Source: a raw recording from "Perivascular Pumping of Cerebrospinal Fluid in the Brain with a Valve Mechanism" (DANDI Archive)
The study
The authors image penetrating branches of the middle cerebral artery in living mice by two-photon microscopy, at two depths (0 and 100 µm), while air puffs stimulate the whiskers. They ask how arterial wall motion could move cerebrospinal fluid along the spaces around these vessels.

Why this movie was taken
It is one of many similar recordings, not chosen for what it shows, and may be uneventful. It is recording 10 of male C57BL/6JRj mouse 311, 80 days old. The depth, 100 µm, comes from the session name; the file's stock description says 0 µm. The single grayscale panel shows FITC dye in the blood (excitation 910 nm): lumens are bright, so their width reports vessel diameter; the vessel wall and cerebrospinal fluid are not labelled. The round profile near the centre is the artery in cross-section, with other vessels around it. Baseline 0 to 30 s, air puffs 30 to 60 s (protocol timing), no stimulus 60 to 89 s. There are 178 frames, each averaging 57 raw frames (about 0.5 s), so heartbeat pulsation is not resolved. Contrast is fixed; motion and bleaching are not corrected. Comb-like edges are a scan artefact. Scale is not recorded; the picture may be rotated or mirrored.

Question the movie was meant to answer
Does the artery's lumen diameter differ between baseline, whisker stimulation and the period afterwards, and if so how and when?

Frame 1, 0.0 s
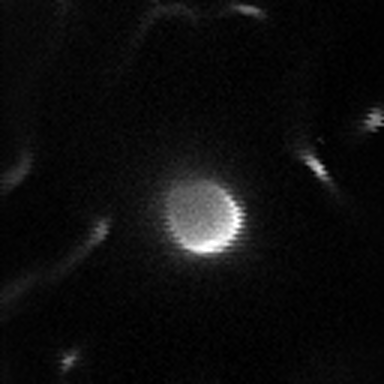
This penetrating arteriole carries blood from the pial middle cerebral artery down into the cortex, where it feeds the capillary bed. FITC fills only the plasma, so the lumen shows up while the endothelium, the encircling smooth muscle, the perivascular fluid space and the surrounding neurons and astrocytes stay dark. In other work, smooth muscle holds such arteries partly constricted. Active neurons, along with interneurons, astrocytes and endothelium, relax it through signals such as nitric oxide, prostaglandins and potassium, usually widening the vessel within seconds. The air puffs at 30 s will test whether whisker input does this here; an expanding wall could push on the fluid around it.

For now the artery is in its unstimulated state, open and perfused, with a nearly circular lumen about a fifth of the field wide, as expected of a vessel cut almost across its axis. Its tone cannot be judged from one frame. Plasma signal is stronger in a crescent along one side of the lumen, probably a plasma-rich, red-cell-poor layer or a slight tilt of the vessel, though uneven light loss through overlying blood is also possible. Thin segments nearby, probably capillaries, also contain dye and pass in and out of the optical plane, so they can serve as references for tissue movement.

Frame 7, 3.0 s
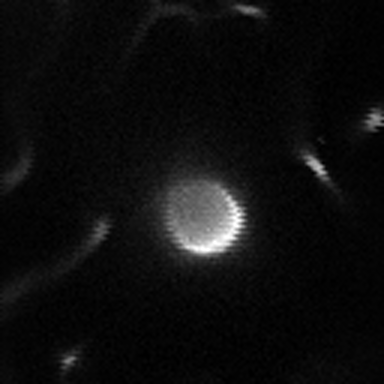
The arteriole holds a steady calibre through these first three seconds of rest: its lumen keeps the same width and near-circular outline to within the blur of its edge. Smooth muscle tone and blood pressure are therefore probably in balance, with no constriction or dilation large enough to see. Spontaneous vasomotion in mouse cortical arterioles typically cycles near 0.1 Hz, so this stretch covers only about a third of a cycle and cannot rule out slow swings later in the baseline.

The neighbouring capillaries stay in place and in focus, so the tissue is not drifting and the steady lumen is not a by-product of a shifting plane. The stronger plasma signal along one side of the lumen also persists in every frame. That argues against a passing fluctuation in red cells, but still fits a stable cell-poor layer, vessel tilt or uneven light loss.

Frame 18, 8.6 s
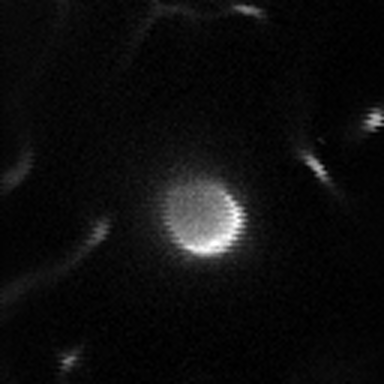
The arteriole stays open at nearly the same calibre as rest continues. At most it has relaxed very slightly: by 8.6 s the lumen edge on the crescent side lies marginally further out than at 3.0 s, a few percent of the diameter at best and close to the edge blur, so I would not call it a dilation. The surrounding capillaries keep their positions and focus, so a large tissue shift is not hiding a bigger change.

The recording now spans most of one typical 0.1 Hz vasomotion cycle without an obvious swing. Smooth muscle tone is therefore probably fairly stable here, although a small or slower oscillation could be starting. The plasma crescent is still on the same side but a little dimmer; a slight change in red-cell distribution or in focus could explain that, and it says little about tone by itself. Any response to the air puffs will have to exceed this small resting variation.

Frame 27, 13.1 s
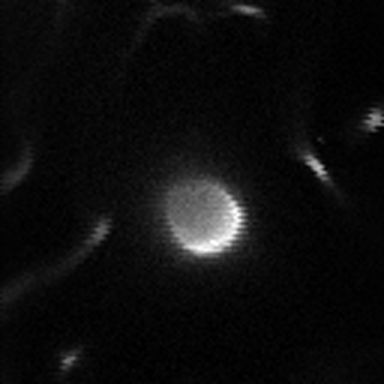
The arteriole keeps its resting calibre through 13.1 s, with no change in lumen width beyond the edge blur and the flicker between neighbouring frames. The marginal outward shift noted at 8.6 s has not grown into a dilation. Rest now covers a little more than one typical 0.1 Hz cycle without a clear swing, so smooth muscle tone is probably still balanced against pressure, although a slower or smaller oscillation remains possible.

The faint capillary arching far from the artery shows a slightly different stretch of its path, and the tail of the oblique capillary beside the artery is a little more visible, while the brighter segments hold their positions. This probably reflects a small shift in depth rather than new flow, since these vessels slope through the optical plane. Such a shift barely alters the width of a vessel running nearly straight down, so it does not undermine the stable baseline.

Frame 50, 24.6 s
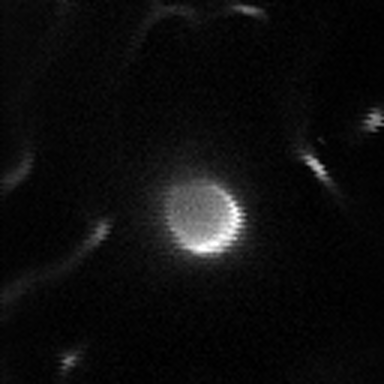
The arteriole is still holding its resting calibre late in the baseline. From 13.1 to 24.6 s the lumen keeps its near-circular outline, and any differences in width are no larger than the edge blur and the variation between neighbouring frames. Rest now spans more than two typical 0.1 Hz vasomotion cycles, and no repeated widening and narrowing has appeared. Smooth muscle is therefore probably keeping a nearly constant tone against a fairly steady pressure, though oscillations of a few percent would be hard to see.

The surrounding capillaries keep their positions and focus, so tissue movement is unlikely to be masking a change in the artery. The plasma crescent also stays on the same side, which fits a fixed feature of flow, vessel tilt or optics better than a passing cluster of red cells. This stable stretch, still before the scheduled air puffs, gives a usable reference for judging the whisker response.

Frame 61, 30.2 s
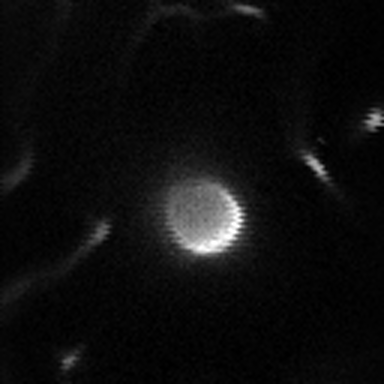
The arteriole reaches the scheduled start of the air puffs at its resting calibre: from 24.6 to 30.2 s its lumen keeps the same width and near-circular outline, within edge blur. The full 30 s of baseline, about three typical 0.1 Hz cycles, has therefore passed without a visible swing, so smooth muscle has probably held a nearly constant tone. The neighbouring capillaries stay in place, so the comparison with rest is not confounded by tissue movement.

At 30.2 s the puffs have been on for at most a fraction of a second by protocol timing, within a single averaged frame. In other work, whisker-evoked dilation of cortical arterioles starts roughly half a second to a second after onset and takes a few seconds to develop, because neural signals must first lower calcium in the smooth muscle. An unchanged lumen here is thus expected and says nothing yet about whether this artery responds.

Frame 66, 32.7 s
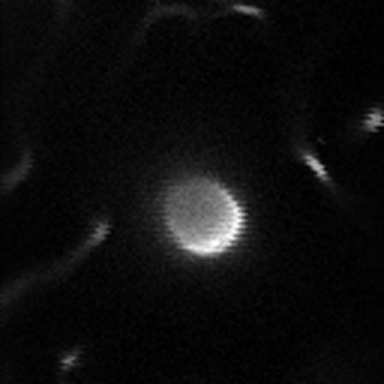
The arteriole begins to dilate about 2 to 2.5 s into the scheduled air puffs, most likely because its smooth muscle is relaxing. Its lumen keeps its resting width until about 31.7 s, then widens from about 32.2 s, and by 32.7 s it is roughly 2% wider than at rest. That is about three times the frame-to-frame scatter of the baseline, so it stands out from the resting variation, though it is still small. The timing suits relaxation driven by whisker-activated cells, although the puff times come from the protocol and no neural signal was recorded.

The plasma signal inside the lumen starts to fall at the same time, by about 4%, while the brighter capillaries hold their positions. More red cells in the vessel, more blood in dilating vessels overhead, or a small depth shift could each dim it. If the muscle really is relaxing, the widening should continue and involve opposite sides of the wall.

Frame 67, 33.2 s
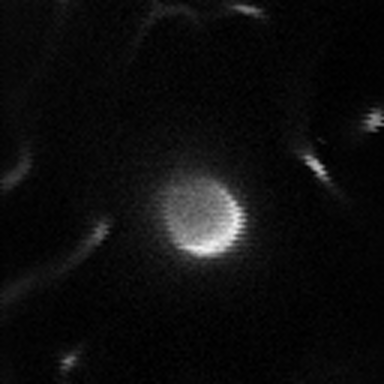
The arteriole keeps relaxing over this half second, about 3 s into the scheduled puffs, though the step between the two frames is small. Its lumen is now 2 to 3% wider than at rest, about four times the baseline scatter, and both the base of the crescent and the dim side contribute. A widening that persists and adds up frame by frame is what slow smooth muscle relaxation should produce, and is harder to explain by flicker.

The plasma signal in the lumen drops further, to about 7% below rest, and the crescent is dimmer and more diffuse. A small depth shift, perhaps from the mouse moving in response to the puffs, could contribute, as could more red cells in the vessel or more absorbing blood in dilated vessels above it. Defocus alone would soften the edge at a fixed place, so the test is whether the wall goes on moving outward.

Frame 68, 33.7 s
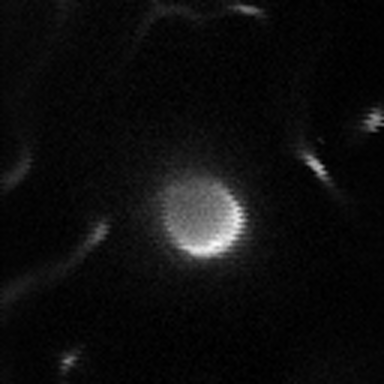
The arteriole dilates faster now, about 3.7 s into the scheduled puffs: within half a second its lumen grows from 2 to 3% to about 4% wider than at rest. The crescent side, its base and the dim side all move outward, so the vessel is widening and not merely shifting sideways. Smooth muscle is therefore probably relaxing around the whole wall. In other work whisker puffs dilate penetrating arterioles rapidly, with the first peak inside 5 s (PMC9780254), and this segment is on a similar course.

The nearest capillary on the artery's dim side starts to move away from it by roughly 1% of the artery's diameter, as expected if the expanding wall pushes on its surroundings. The plasma signal in the lumen keeps falling while the capillary beside the crescent side holds its place, so a general loss of focus is unlikely to explain the widening.

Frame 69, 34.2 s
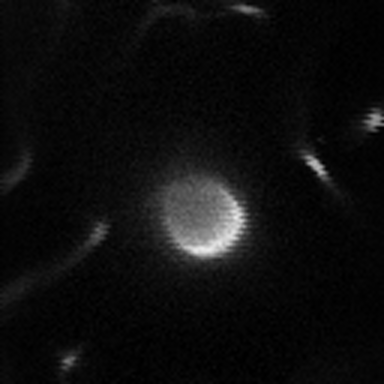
The arteriole reaches its widest lumen at about 34.2 s, roughly 4 s into the scheduled puffs. It is now about 6% wider than at rest, 4 to 7% depending on where the blurred edge is set, which is about 12% more cross-sectional area. Every side of the lumen has moved outward, the dim side and base most, so smooth muscle has probably relaxed around the whole circumference. A peak within 5 s matches the fast phase of whisker-evoked dilation in other work (PMC9780254).

The tip of the capillary nearest the dim side is pushed away from the artery by about 2% of the artery's diameter. Wall expansion therefore reaches the surrounding tissue, as reported around dilating arterioles in awake mice (PMC7441569). The unlabelled fluid space must lie between the two, but its own narrowing cannot be seen. Plasma signal in the lumen is about 13% below rest, possibly from more red cells or from more absorbing blood above.

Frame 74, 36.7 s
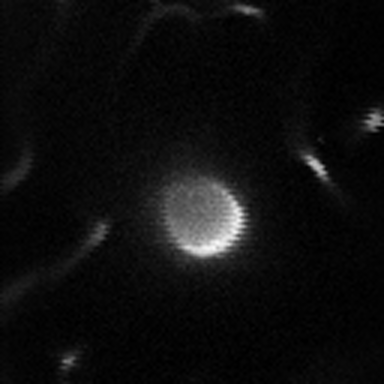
The arteriole has passed its first peak and is narrowing slowly while the scheduled puffs continue. It stays about 5 to 6% wider than at rest until roughly 35.7 s, then eases to about 4% by 36.7 s. Smooth muscle is therefore probably regaining some tone 6.7 s into stimulation. In other work neuronal calcium peaks just after whisker stimulation starts and declines during a 30 s train (PMC9780254), so weakening drive could account for the partial recovery, although no neural signal was recorded here.

The lumen is still wider than at 30.2 s on the crescent side, the base and the dim side, which sideways motion cannot produce. The nearest capillary on the dim side moves part of the way back toward the artery as the wall recedes, and the plasma signal in the lumen recovers a little. That both follow the diameter favours a true dilation over a wandering focus.

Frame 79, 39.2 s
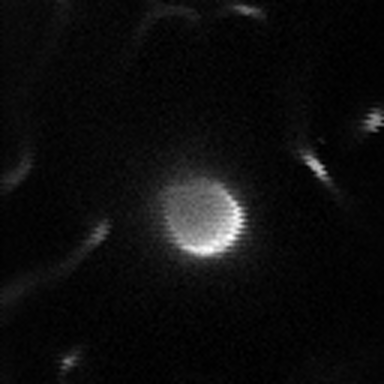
The arteriole goes on narrowing as the scheduled puffs pass 9 s, but it is still dilated: its lumen eases from about 4% to about 3% wider than at rest. The slow return, over several seconds after a rise of about two, suits smooth muscle gradually regaining tone while stimulation lasts. The sustained widening seen in some other work, in which diameter grows further during a 30 s stimulus, has not begun here.

The nearest capillary on the dim side is close to its resting position again, and the plasma signal in the lumen has climbed to about 7% below rest. Displacement of the tissue thus tracks the artery's expansion and recovery. The brighter capillaries elsewhere hold their places, so bulk tissue motion is unlikely to be making the change in width.

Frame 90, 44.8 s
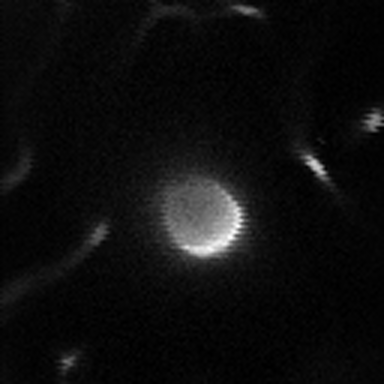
The arteriole first loses most of its dilation, then abruptly starts to widen again near the midpoint of the scheduled puffs. From 39.2 s its lumen narrows to only 1 to 2% above resting width by about 43.5 s. Between 44.3 and 44.8 s it widens to about 4%, mostly within half a second. Smooth muscle probably tightened almost back to its resting tone and then relaxed afresh, almost 15 s into stimulation.

In other work long whisker stimulation produces a second, more gradual widening that needs astrocyte calcium and NMDA receptors (PMC9780254). This rise is too sudden to fit that slow phase neatly, so a fresh burst of neural input, or movement and arousal of the mouse, is an alternative; neither was recorded. The plasma signal in the lumen falls again as the lumen widens, as it did at the first dilation.

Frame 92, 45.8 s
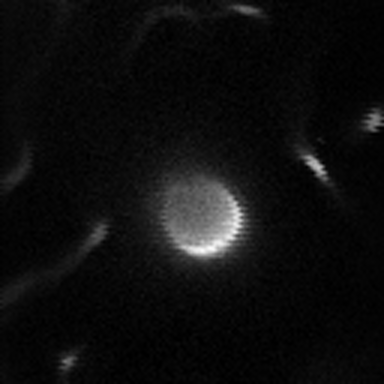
The arteriole continues its second dilation, reaching about 5% wider than at rest by 45.8 s, almost 16 s into the scheduled puffs. The widening is uneven: the dim side and the base beneath it move well outward, whereas the crescent side moves little. The lumen's centre has shifted slightly toward the dim side, so expansion and a small sideways movement of the vessel probably combine, the shift cancelling part of the outward motion on the crescent side.

The nearest capillary on the dim side is displaced away from the artery again, by roughly 2% of the artery's diameter, and the plasma signal in the lumen is about 12% below rest. Both changes repeat what accompanied the first dilation. The dim edge is also softer, so a small depth shift may add to its apparent travel, but smooth muscle relaxation remains the simplest explanation for the wider lumen.

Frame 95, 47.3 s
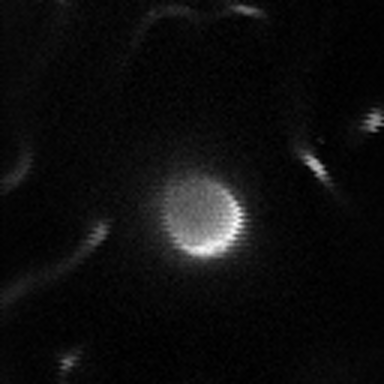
The arteriole holds its second dilation a little over 17 s into the scheduled puffs, with the lumen close to 5% wider than at rest from 45.8 to 47.3 s. Smooth muscle is probably still relaxed, and has not yet begun to tighten clearly. This plateau is slightly lower than the first peak, but its rise, its lower plasma signal and the displaced capillary on the dim side resemble the first one.

The dim side stays outward while the crescent side remains near its resting position, so the vessel still sits slightly toward the dim side. The broad, softly graded crescent could reflect a changed mix of plasma and red cells in faster or fuller flow, or slight defocus, and the dye alone cannot separate these.

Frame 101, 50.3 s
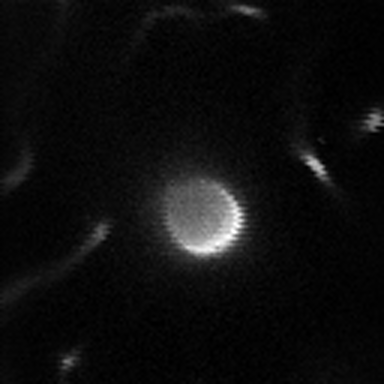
The arteriole narrows again while the scheduled puffs continue: its lumen eases from about 5% to between 2 and 3% wider than at rest between 47.3 and 50.3 s. Smooth muscle is probably regaining tone after the second dilation, at a pace similar to its recovery from the first. This segment therefore responds to the long stimulus with two transient widenings separated by about 11 s, and not with one sustained or steadily growing dilation.

The nearest capillary on the dim side moves back toward its earlier position as the wall recedes, and the plasma signal in the lumen recovers to about 6% below rest. The crescent thins at the same time, consistent with the return toward resting flow or focus.

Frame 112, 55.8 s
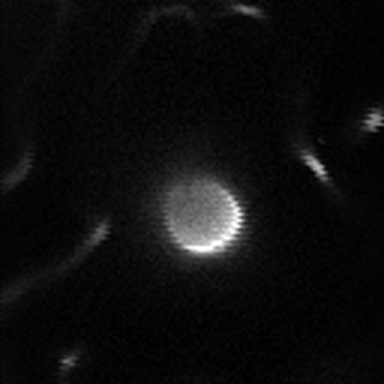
The arteriole finishes most of its recovery before the scheduled puffs end. Its lumen narrows from 2 to 3% above resting width at 50.3 s to about 1% by roughly 53 s, and stays there to 55.8 s, almost 26 s into stimulation. Smooth muscle has therefore probably returned nearly to its resting tone although the puffs should still be running, so the response adapts and does not last as long as the stimulus. This is a return from dilation, since the lumen has not dropped below its resting width.

The inward movement is largest where the wall had moved out most, on the dim side and the base beneath it. The plasma signal in the lumen is back to within a few percent of rest, and the thinner, sharper crescent goes with that recovery.

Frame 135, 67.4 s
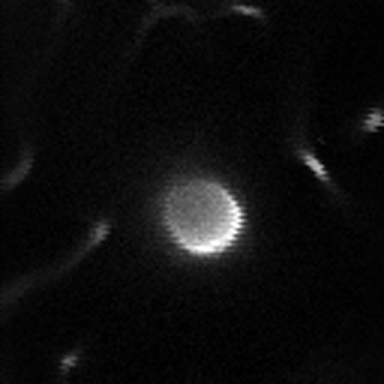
The arteriole passes the scheduled end of the air puffs at 60 s without a step in calibre. Its lumen stays about 1% wider than at rest from 55.8 s until the mid-60s, then eases to about half a percent by 67.4 s. Smooth muscle had probably regained nearly all its tone before the puffs stopped, so switching them off left little dilation to undo. There is no undershoot below resting width.

A fresh dilation when the puffs stop is also missing. In other work mice often start running when whisker stimulation ends as well as when it begins (PMC9780254), and such movement or arousal could widen cortical arterioles; behaviour was not recorded here. The remaining 1% is close to the baseline scatter and rests mostly on the soft dim edge, so a slight shift in focus or vessel position could explain it.

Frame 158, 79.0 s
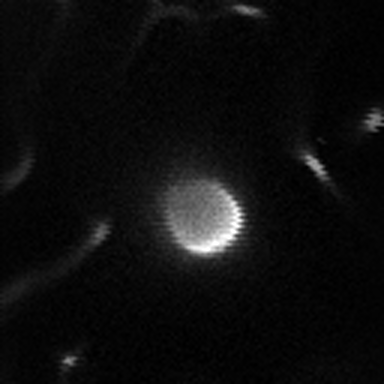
The arteriole completes its return to resting calibre in this interval: the last half to one percent of extra width is gone by about 72 s, and the lumen then matches its baseline width to within half a percent up to 79.0 s. Smooth muscle has therefore probably settled at its earlier tone, about 12 s after the scheduled end of the puffs, with neither a delayed dilation nor a lasting constriction.

The plasma signal in the lumen and the nearest capillary on the dim side are both back at their baseline values, which supports a full recovery of the vessel and its surroundings. With the wall almost still over these seconds, slow dilation is displacing little perivascular fluid at this stage; heartbeat pulsation is averaged out and cannot be judged.

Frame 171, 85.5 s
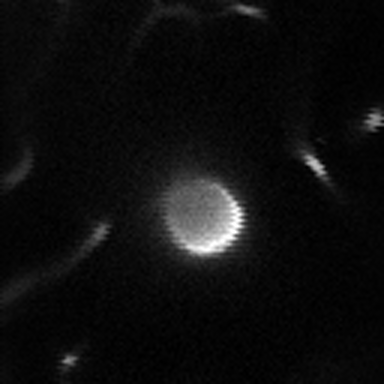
The arteriole widens very slightly as the recording nears its end. From 79.0 s its lumen stays at resting width until about 82 s, then grows to about 1% above it by 85.5 s, some 25 s after the scheduled end of the puffs. The edge moves outward by small amounts around most of the lumen. Smooth muscle may be relaxing a little, but this is only about twice the baseline scatter and similar to the slow drift of calibre during rest, so spontaneous vasomotion is the likelier reading and a late whisker response is unlikely.

The plasma signal in the lumen does not fall with this widening as it did during the two stimulated dilations, and the arching capillary shows its bend a little more clearly. A slow shift in depth is therefore another possible contributor.

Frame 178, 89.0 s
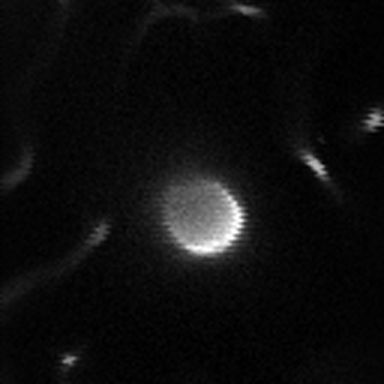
The arteriole ends the recording about 2% wider than at rest, 29 s after the scheduled end of the puffs, having crept up from about 1% at 85.5 s. The widening is slow and modest, a third of the first stimulated peak. Since the lumen had already returned fully to rest in the 70s, this is a new, small relaxation and not a failure to recover. Spontaneous vasomotion or a change in the animal's state could cause it, and a slow drift in depth, suggested by gradual brightness changes in some small vessels, could add to it.

The plasma crescent has kept to the same side for the full 89 s, favouring a stable cell-poor layer, vessel tilt or uneven light loss. Over the whole recording this segment dilated twice during the scheduled puffs, by about 6% near 34 s and about 5% near 46 s, each time recovering most of the way while stimulation continued.

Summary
This penetrating arteriole carries blood from the pial middle cerebral artery into the cortex. Smooth muscle tone, balanced against pressure, sets its calibre, and in other work whisker-activated cells relax that muscle. FITC reports only the plasma-filled lumen. From 0 to 30.2 s the artery held a nearly constant width, wandering by about 1% with no regular vasomotion.

During the scheduled puffs it dilated twice. The lumen began to widen about 2 s after onset and peaked at 34.2 s, about 6% wider than at rest (4 to 7% depending on where the blurred edge is set, or roughly 12% in area). It narrowed to 1 to 2% above rest by 43.5 s, widened abruptly from 44.3 s to about 5% near 46 s, and fell to about 1% by 53 s. At 60 s there was no step. The lumen was back at resting width by about 72 s and then crept up by about 2% from 82 s to the end. The changes between neighbouring frames are mostly smaller than the edge blur, so they are hard to see by eye.

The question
Yes, lumen diameter differs. Averaged over 30 to 60 s it is about 2.5% above baseline, but the response is two transient dilations, not a plateau. From 60 to 89 s the average is within about 1% of baseline. Both dilations exceed the baseline scatter of under 1% several times over and appear with several edge definitions. In the first, every side moves outward, which sideways motion cannot produce; the second combines widening with a small shift toward the dim side. Two other recordings of this mouse also dilate shortly after puff onset, by about 10 to 12%, with a second rise near 45 s. That makes a link to the stimulus likely. Puff times come from the protocol, behaviour was not recorded, and slight focus changes could alter the sizes. A fast peak within 5 s matches other work (PMC9780254).

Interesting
1. The artery nearly recovers and then dilates again while the puffs continue. In other work the late phase of a 30 s response is gradual and depends partly on astrocytes (PMC9780254), whereas this second rise is abrupt, so renewed neural drive or movement is possible. This recording also lacks the dilation near 60 s seen in the two others from this mouse. Confidence is high in the timing, low in the cause. Running, whisker and pupil tracking with neuronal and astrocyte calcium would test it.

2. The nearest capillary, on the artery's dim side, moves away by up to about 2% of the artery's diameter during each dilation and returns afterwards, less than the facing wall moves. Some of the expansion thus reaches the tissue, as reported around other dilating arterioles (PMC7441569), and the rest may be taken up by the fluid space or compliant tissue between. Confidence is moderate, because the movement is small and seen in one vessel. Labelling the cerebrospinal fluid and astrocyte endfeet would show which compartment narrows.

3. The plasma signal in the lumen falls by about 10% in both dilations and recovers afterwards, but does not fall with the late widening. More red cells in the artery, or more absorbing blood in dilated vessels above it, could do this, as could defocus. Confidence is high that it happens, low about the cause. Labelled red cells, line scans and z-stacks would separate these.

